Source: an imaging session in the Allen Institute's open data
# A visual cortex neuron that is sent every direction and answers to one orientation

One pyramidal neuron in the visual cortex of a mouse responded to stripes of one orientation and hardly at all to the others. Turning the stripes by 45° all but abolished its response. Yet the glutamate arriving at 112 sites on its dendrites, taken together, changed little with that turn. Three directions that the cell ignored delivered as much glutamate as one of the two that made it fire.

Timing did not explain the selectivity either. The inputs pulsed most nearly in unison for the orientation at right angles to the cell's favourite. For its best direction their pulses merged into a steady stream, but so they did for two directions it ignored. The clearest sign of the cell's preference among its inputs was a modest surplus of like-minded synapses, scattered among many with other tastes.

## The cell and the experiment

Pyramidal neurons in layer 2/3 of primary visual cortex collect thousands of excitatory synapses from layer 4, from their neighbours, from the thalamus and from other cortical areas. Many fire only for edges of a particular orientation. How much of that selectivity is delivered by the synapses, and how much is made by the receiving cell, is best judged by watching input and output together.

This neuron, in a 14-week-old male mouse, carried two fluorescent sensors. A green one on its surface, iGluSnFR4f, reported glutamate released onto it. That sensor is known to resolve release at single synapses in the living brain (Aggarwal et al., 2025, Nature Methods). It shows what the sending axon does, but not how strongly the receiving cell is moved. A red calcium sensor, jRGECO1a, served as a stand-in for firing at the cell body, or soma.

A fast two-photon microscope followed two planes at once. The lower, about 160 µm deep, held the soma and 31 usable input sites. The upper, about 110 µm deep, held 81 more. The sites lay 49 to 223 µm from the soma along the traced dendrites. Only four were on the apical tree. The rest of those in the upper plane sat on other dendrites that climb obliquely from the soma.

The head-fixed mouse watched full-screen gratings drifting in eight directions, each shown for two seconds with a one-second pause. Two stripe cycles passed every second. Each direction was recorded 43 times over about 18 minutes, and the soma was captured on 41 of them. Opposite directions, such as 90° and 270°, share one stripe orientation and are called an axis here. Response sizes are percentage changes in fluorescence from the resting level in the pauses. All measurements come from this one cell.

## The output is far sharper than the summed input

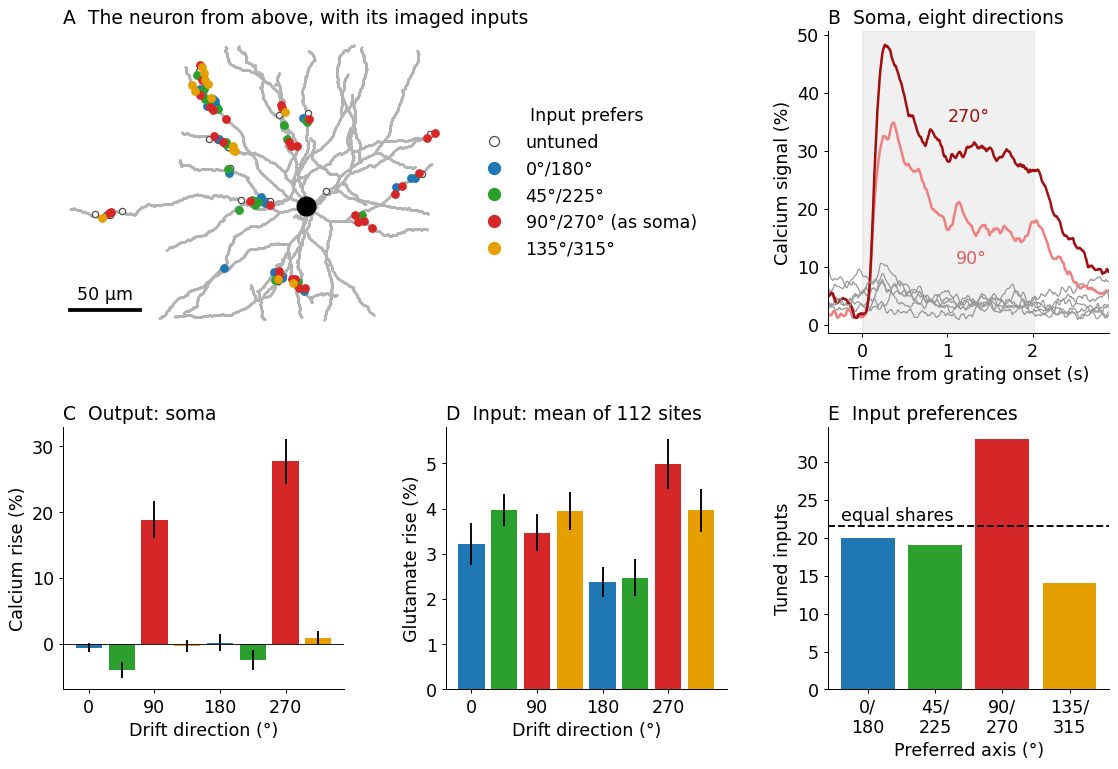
The soma's calcium signal rose by 28% on average during 270° motion and by 19% during 90° motion (panels B and C). No other direction raised it by more than 1%. The rise began about 80 ms after the grating appeared. A clear opening transient occurred on 37 of 41 trials at 270° and 33 of 41 at 90°, against 13 of 245 trials in the other six directions.

Individual inputs were selective too: 86 of the 112 distinguished among directions more than shuffled trials would allow. But they disagreed with one another, so their average rose for every grating, by between 2.4% and 5.0% (panel D). The largest rise did come at 270°, the soma's best direction. At 90°, however, the rise was 3.5%, while 45°, 135° and 315° each gave 4.0%. No simple threshold on this average could pass 90° and reject those three.

Overall, the soma's axis drew 1.3 times as much extra glutamate as the other directions. That small advantage depended on which synapses were sampled, and it fell to 1.1 without the single strongest one. One result points the other way. When brighter sites were allowed to count for more, the advantage grew to 1.7, although 90° still only tied with its neighbours.

Earlier work found that inputs of many orientations converge on single neurons in mouse visual cortex (Jia et al., 2010, Nature). The firing threshold probably does much of the sharpening. For this cell it would need help, from unequal synaptic strengths, from inhibition, or from inputs outside the imaged sample.

## Like-minded inputs are somewhat more numerous, but no more vigorous

Of the 86 tuned inputs, 33 preferred the soma's axis, or 38% where equal shares would give 25% (p = 0.006; panel E). The other three axes had 20, 19 and 14. Nearly two thirds of the tuned inputs therefore favoured an orientation that the cell did not report. The surplus is fragile, because eight of the 33 barely rose, or merely fell least, on that axis. Among the 72 tuned inputs clearly excited by their best axis, 25 matched the soma (35%, p = 0.08).

The like-minded inputs gave no larger glutamate signals. Their median response to their own best axis was 7%, against 11% for the other tuned inputs, a difference short of significance. Only three of the ten strongest inputs shared the soma's axis. Shown stripes at right angles to their preference, like-minded inputs typically dipped 1.3% below their resting level, whereas other tuned inputs still rose by 2.3%. Both groups lost about 8 percentage points with that turn, so the like-minded responses sat lower without being more deeply tuned.

The bias may be concentrated at the soma's own depth. In the lower plane, the soma's axis drew 1.7 times the glutamate of other directions, and 90° and 270° were the two best stimuli. In the upper plane the ratio was 1.1. This is only a hint, because the lower sample was small and the difference between planes was not significant. Depth was also confounded with branch, as the planes mostly sampled different dendrites.

One possible source of the surplus is that cells which fire together tend to keep their connections. If so, the postsynaptic side of those synapses may also be stronger, which a glutamate sensor cannot see. The same orientation might instead be common throughout the surrounding cortex, which was not surveyed.

## The inputs pulse together for stripes the cell ignores

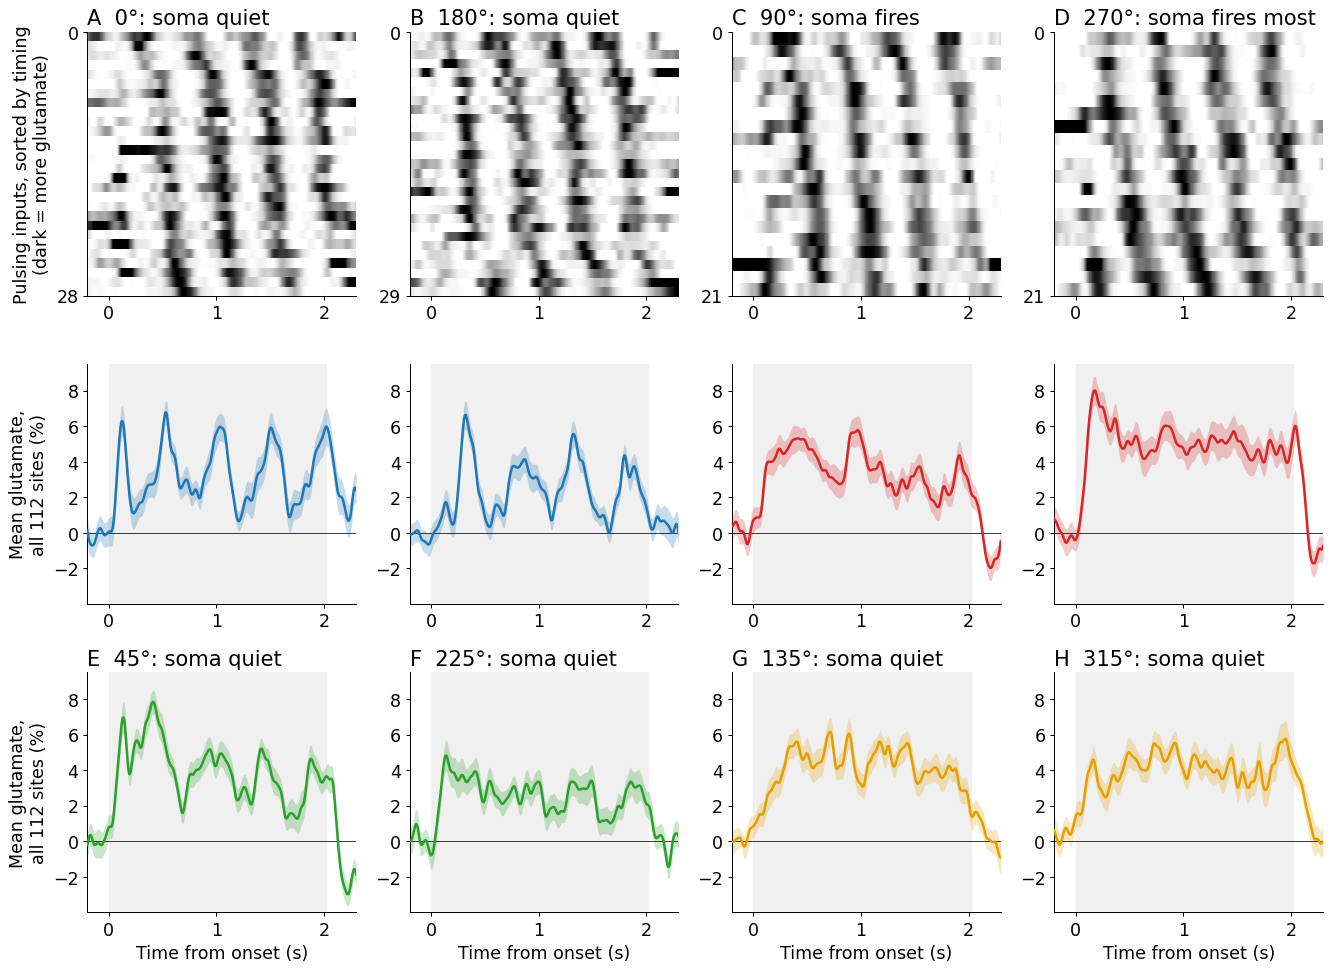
Most inputs followed the individual stripes. At 72 of the 112 sites, glutamate rose and fell twice a second, in step with the grating, for at least one direction. Such pulsing is expected from a sending neuron that cares exactly where light and dark fall, as thalamic cells and cortical simple cells do. Its depth varied widely. Among 68 well-driven inputs, only 15 had a pulse amplitude larger than their average response, the usual mark of a simple cell.

A neuron could gain selectivity if these pulses coincided for its preferred stimulus and scattered for others. The sampled inputs did not behave that way. At 0° and 180°, where the soma was quiet, the pulses lined up more than random timing would allow (p < 0.001 and p = 0.015). The summed input swung up and down by 62% and 68% of its mean rise (panels A and B). Its crests at 0° reached about 6%, as high as anything delivered at 90°, and still the soma did not respond.

At 270°, single inputs pulsed about as strongly as they did at 0°, but at different moments in the cycle. Their sum swung by only 5% of its mean and formed a plateau (panel D). Plateaus also formed at 135° and 315°, with swings of 11% and 6%, and there the soma stayed quiet (panels G and H). At 90° the pulses were partly aligned and the sum swung by 30%, much as at 45° and 225°, yet only 90° made the soma fire (panels C, E and F). Neither waves nor plateaus marked out the cell's choice.

The waves at 0° and 180° appeared in both planes and in both halves of the session. Stray light from the screen is an unlikely cause, because nearly dark sites and the soma's own green fluorescence showed no comparable rhythm.

Pooling inputs with staggered timing is the classic recipe for a complex cell, which signals orientation wherever the stripes happen to lie. The plateau at 270° fits that recipe, though randomly timed inputs would produce it too. The soma fitted only in part: its average signal had no ripple at 270°, but its separate calcium transients still favoured one part of the cycle. Why the waves at 0° failed is a guess. Inhibitory neurons driven by the same stripes could rise in step and cancel each crest.

## One synapse is more selective for direction than the cell it feeds

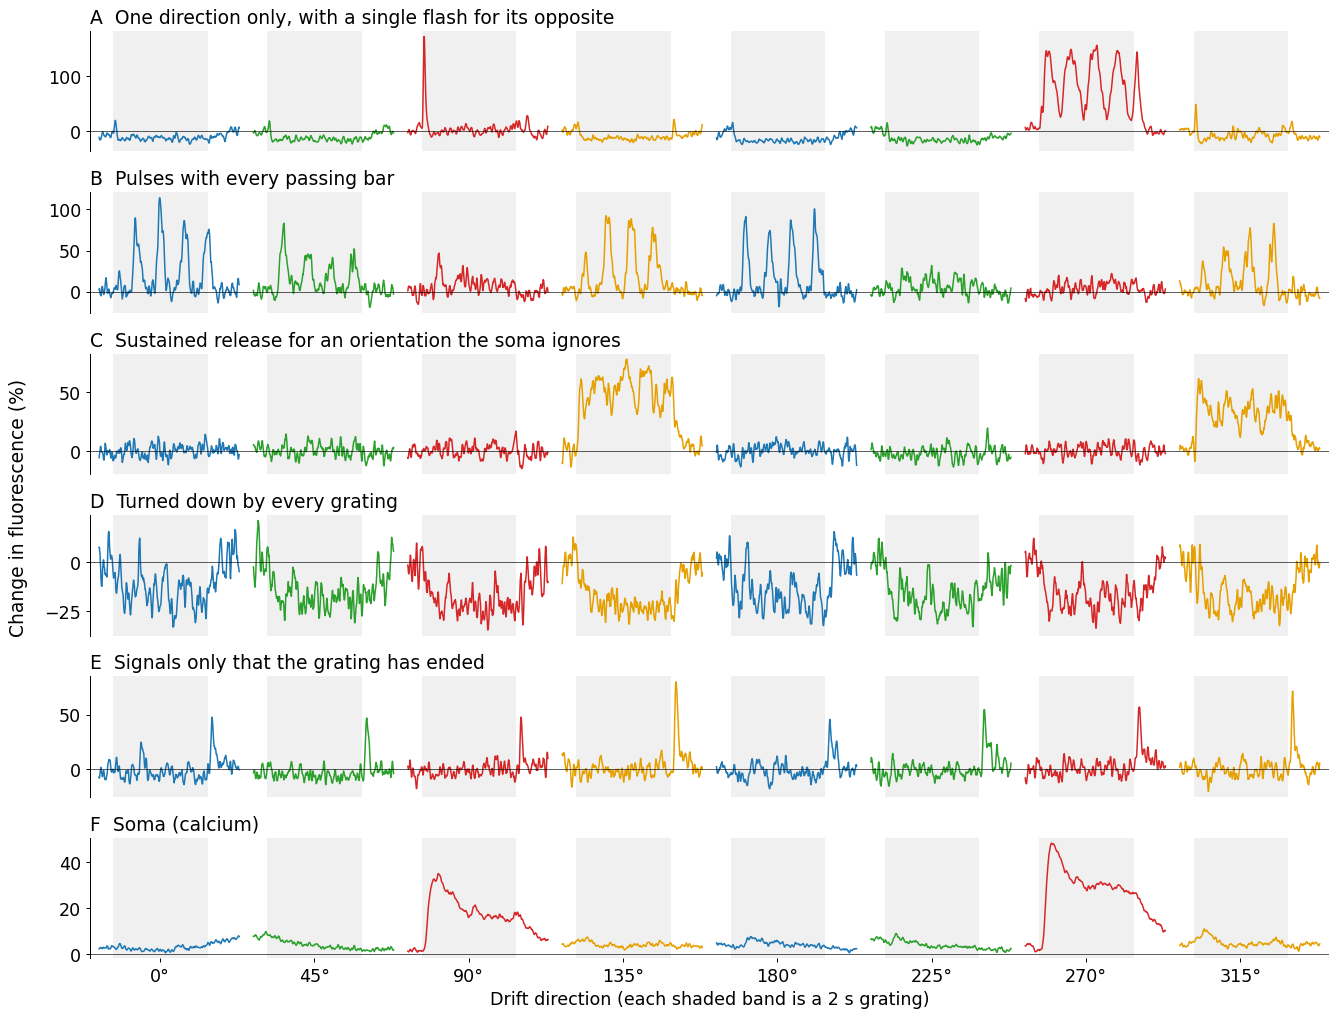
The strongest input, 149 µm out along a dendrite, kept releasing for one direction only, in a pulse with each stripe (panel A). At 270° its signal rose by 89% on average, about seven times the best response of a typical tuned input. Six other directions pushed it 8% to 17% below its resting level. Other inputs pulsed for many directions (panel B) or released steadily for an orientation the soma ignored (panel C).

The remaining direction, 90°, drew a single flash from the strongest input. Glutamate peaked at more than 200% (less in the smoothed figure) just 45 ms after the grating appeared, stayed above half that height for about 35 ms, and then fell back for the rest of the stimulus. The flash was present on 33 of 43 trials and came before the soma began to respond.

A plausible reading is that the sending neuron first reacts to the sudden appearance of correctly oriented stripes, before there has been enough movement to reveal their direction. Delayed inhibition, or the arrival of slower inputs, would then shut it off. The stripes' starting position probably matters too, since the same orientation at 270° gave an opening flash only a quarter as large. The speed suggests a source only a few synapses from the eye, in the thalamus or layer 4, but the axon was not identified.

Even this input did not command the cell. The soma responded at 90° whether or not the flash occurred, and flash size did not predict its response once the slow decline of both over the session was allowed for.

## A tenth of the inputs are turned down by gratings

Averaged over directions, gratings reliably raised glutamate at 51 sites and lowered it at 11. Eight of those 11 fell below their resting level for all eight directions. The median drop was 4% and the largest was 18% (panel D). These axons evidently release glutamate during the blank pauses, so part of the cell's excitation is withdrawn whenever stripes appear.

The withdrawal was about as quick as the excitation. The typical suppressed site reached half its drop about 75 ms after onset, against about 105 ms for the typical rise, with wide scatter in both groups. Two sites gave a brief burst before falling. The drop was also local. Other sites within 6 µm rose on average while the suppressed site fell, which argues against tissue movement or a general dimming.

Another input barely responded during any grating but released a burst about 100 ms after each one ended, whatever its direction, peaking near 60% (panel E). The neuron is thus told about the disappearance of a pattern as well as its presence.

Neurons suppressed by contrast have long been known as a small minority in the visual system, and in mouse visual cortex many of them are inhibitory cells (Millman et al., 2020, eLife). Here a similar signal arrived through excitatory synapses. The senders could be cortical cells silenced by recruited inhibition, or suppressed thalamic cells.

## Neighbouring synapses have unrelated tastes, with one exception

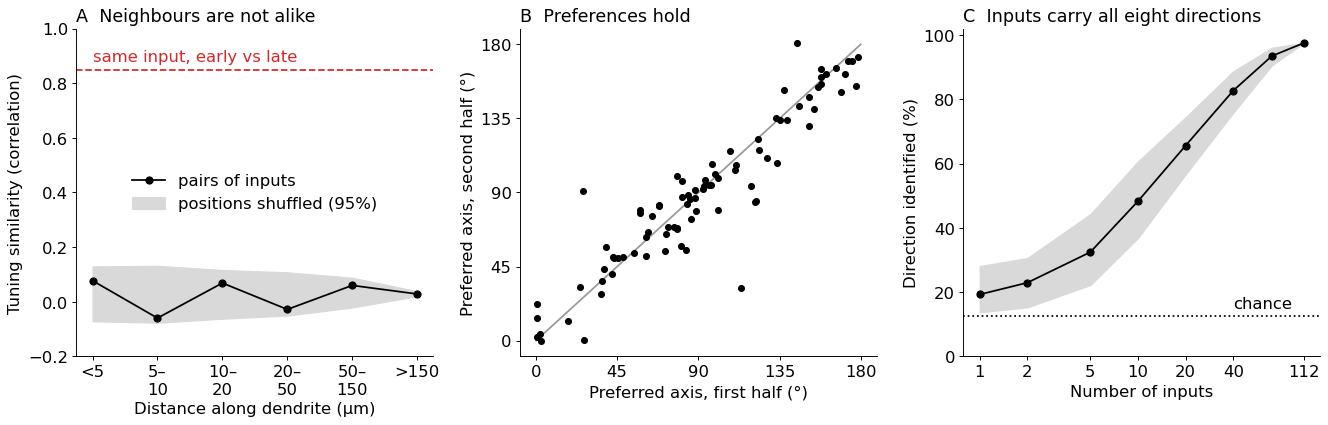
Tuned inputs within 10 µm of each other along a dendrite were no more alike than distant ones. The correlation between their direction preferences averaged 0.02 across 151 pairs, against 0.03 for pairs more than 150 µm apart (panel A). Sharing a branch made no difference, and like-minded inputs lay no closer to the soma than others. Only sites less than 2.5 µm apart in space resembled each other, with a correlation of 0.28. At that range, light or glutamate spilling between sites is a sufficient explanation.

One pair broke the pattern. Two sites 5 µm apart had nearly the same tuning, with a correlation of 0.89, and they also shared their rapid, unrepeatable fluctuations. That second correlation was 0.20, the highest of all 6,216 pairs and about twenty times the usual value at their spacing. It persisted, more weakly, during the blank pauses. The simplest explanation is one axon making two contacts, though this was not confirmed anatomically.

The general disorder agrees with earlier findings that orientation clusters along dendrites in the ferret but not in the mouse (summarised and modelled by Kirchner and Gjorgjieva, 2021, Nature Communications). Mouse synapses cluster instead by the part of the scene they watch, which was not mapped here. Mouse neurons also keep their orientation tuning after losing their apical tuft, and it shifts only slightly after the loss of two basal dendrites (Park et al., 2019, Nature Communications). A preference spread thinly over many branches, as here, would be robust in just that way.

## The dendrites receive a stable account of all eight directions

Tuned inputs kept their preferences. Their tuning in the first and second halves of the session correlated at a median of 0.85, matching the 0.86 for random halves. Their preferred axes moved by a median of 7° (panel B), even as the sensor faded by about 17%.

Together the inputs identified the direction on 98% of held-out trials, where chance is 12.5% (panel C). Ten randomly chosen inputs gave 48%, twenty gave 66% and forty gave 83%. The full set reached 63% within the first 200 ms. Without the 33 like-minded inputs, the remainder still scored 92%.

That information lay in which synapses were active. The average of all inputs identified only 19% of trials, and the size of the soma's response did about as poorly. Distant sites shared little of their trial-to-trial variation, correlating at about 0.05 with measurement noise included, which is probably why each added input helped. The neuron receives enough to tell all eight directions apart and passes on mainly one orientation.

## The answer is stronger when the mouse seems to move

The soma was consistent about its axis but not about how strongly it responded. On that axis, the middle 80% of responses ranged from 4% to 54%. Its response at 90° also fell from 26% to 12% between session halves, while that at 270° went from 29% to 26%. The like-minded inputs, on average, showed no such decline.

Running and pupil size were not available, but brief jolts of the image marked times when the mouse probably moved. On the 11 preferred-axis trials within a few seconds of a jolt, the soma's response averaged 43%, against 20% on the other 71. Summed glutamate was also higher, at 6.6% against 3.8%. Eight of the 11 were at 270°, the stronger direction, but most of the soma's gain remained within that direction alone (43% against 24%). Near jolts the soma was sometimes active even in the pauses, yet the other directions still evoked no response on average. Removing all trials near jolts left the inputs' tuning essentially unchanged.

Across preferred-axis trials, the soma tracked the overall glutamate level weakly, with a correlation of 0.30. Like-minded inputs alone predicted it no better (0.19). The overall link weakened to 0.20, no longer significant, after allowing for movement and image brightness. It vanished when the glutamate level just before each grating was subtracted.

This would fit a slow, general change in excitability more than surges from the matching synapses. Locomotion is known to increase visual responses in these neurons (Pakan et al., 2016, eLife), so arousal is a plausible cause. Movement of the tissue itself cannot be fully excluded.

## What this cell suggests

The picture is of a neuron that is wired broadly, leans modestly towards one orientation, and turns that lean into an almost all-or-none choice. The main reservation is the sample. These sites are a small share of the cell's synapses, they favour active ones, and they omit the apical tuft and the deepest dendrites. Calcium may also miss isolated spikes, making the output look sharper than it is. Within those limits, neither the summed glutamate, nor its synchrony with the stripes, nor its clustering along branches accounted for the cell's choice. Synaptic strength, inhibition and amplification within dendrites, none measured here, are candidates for the remainder.

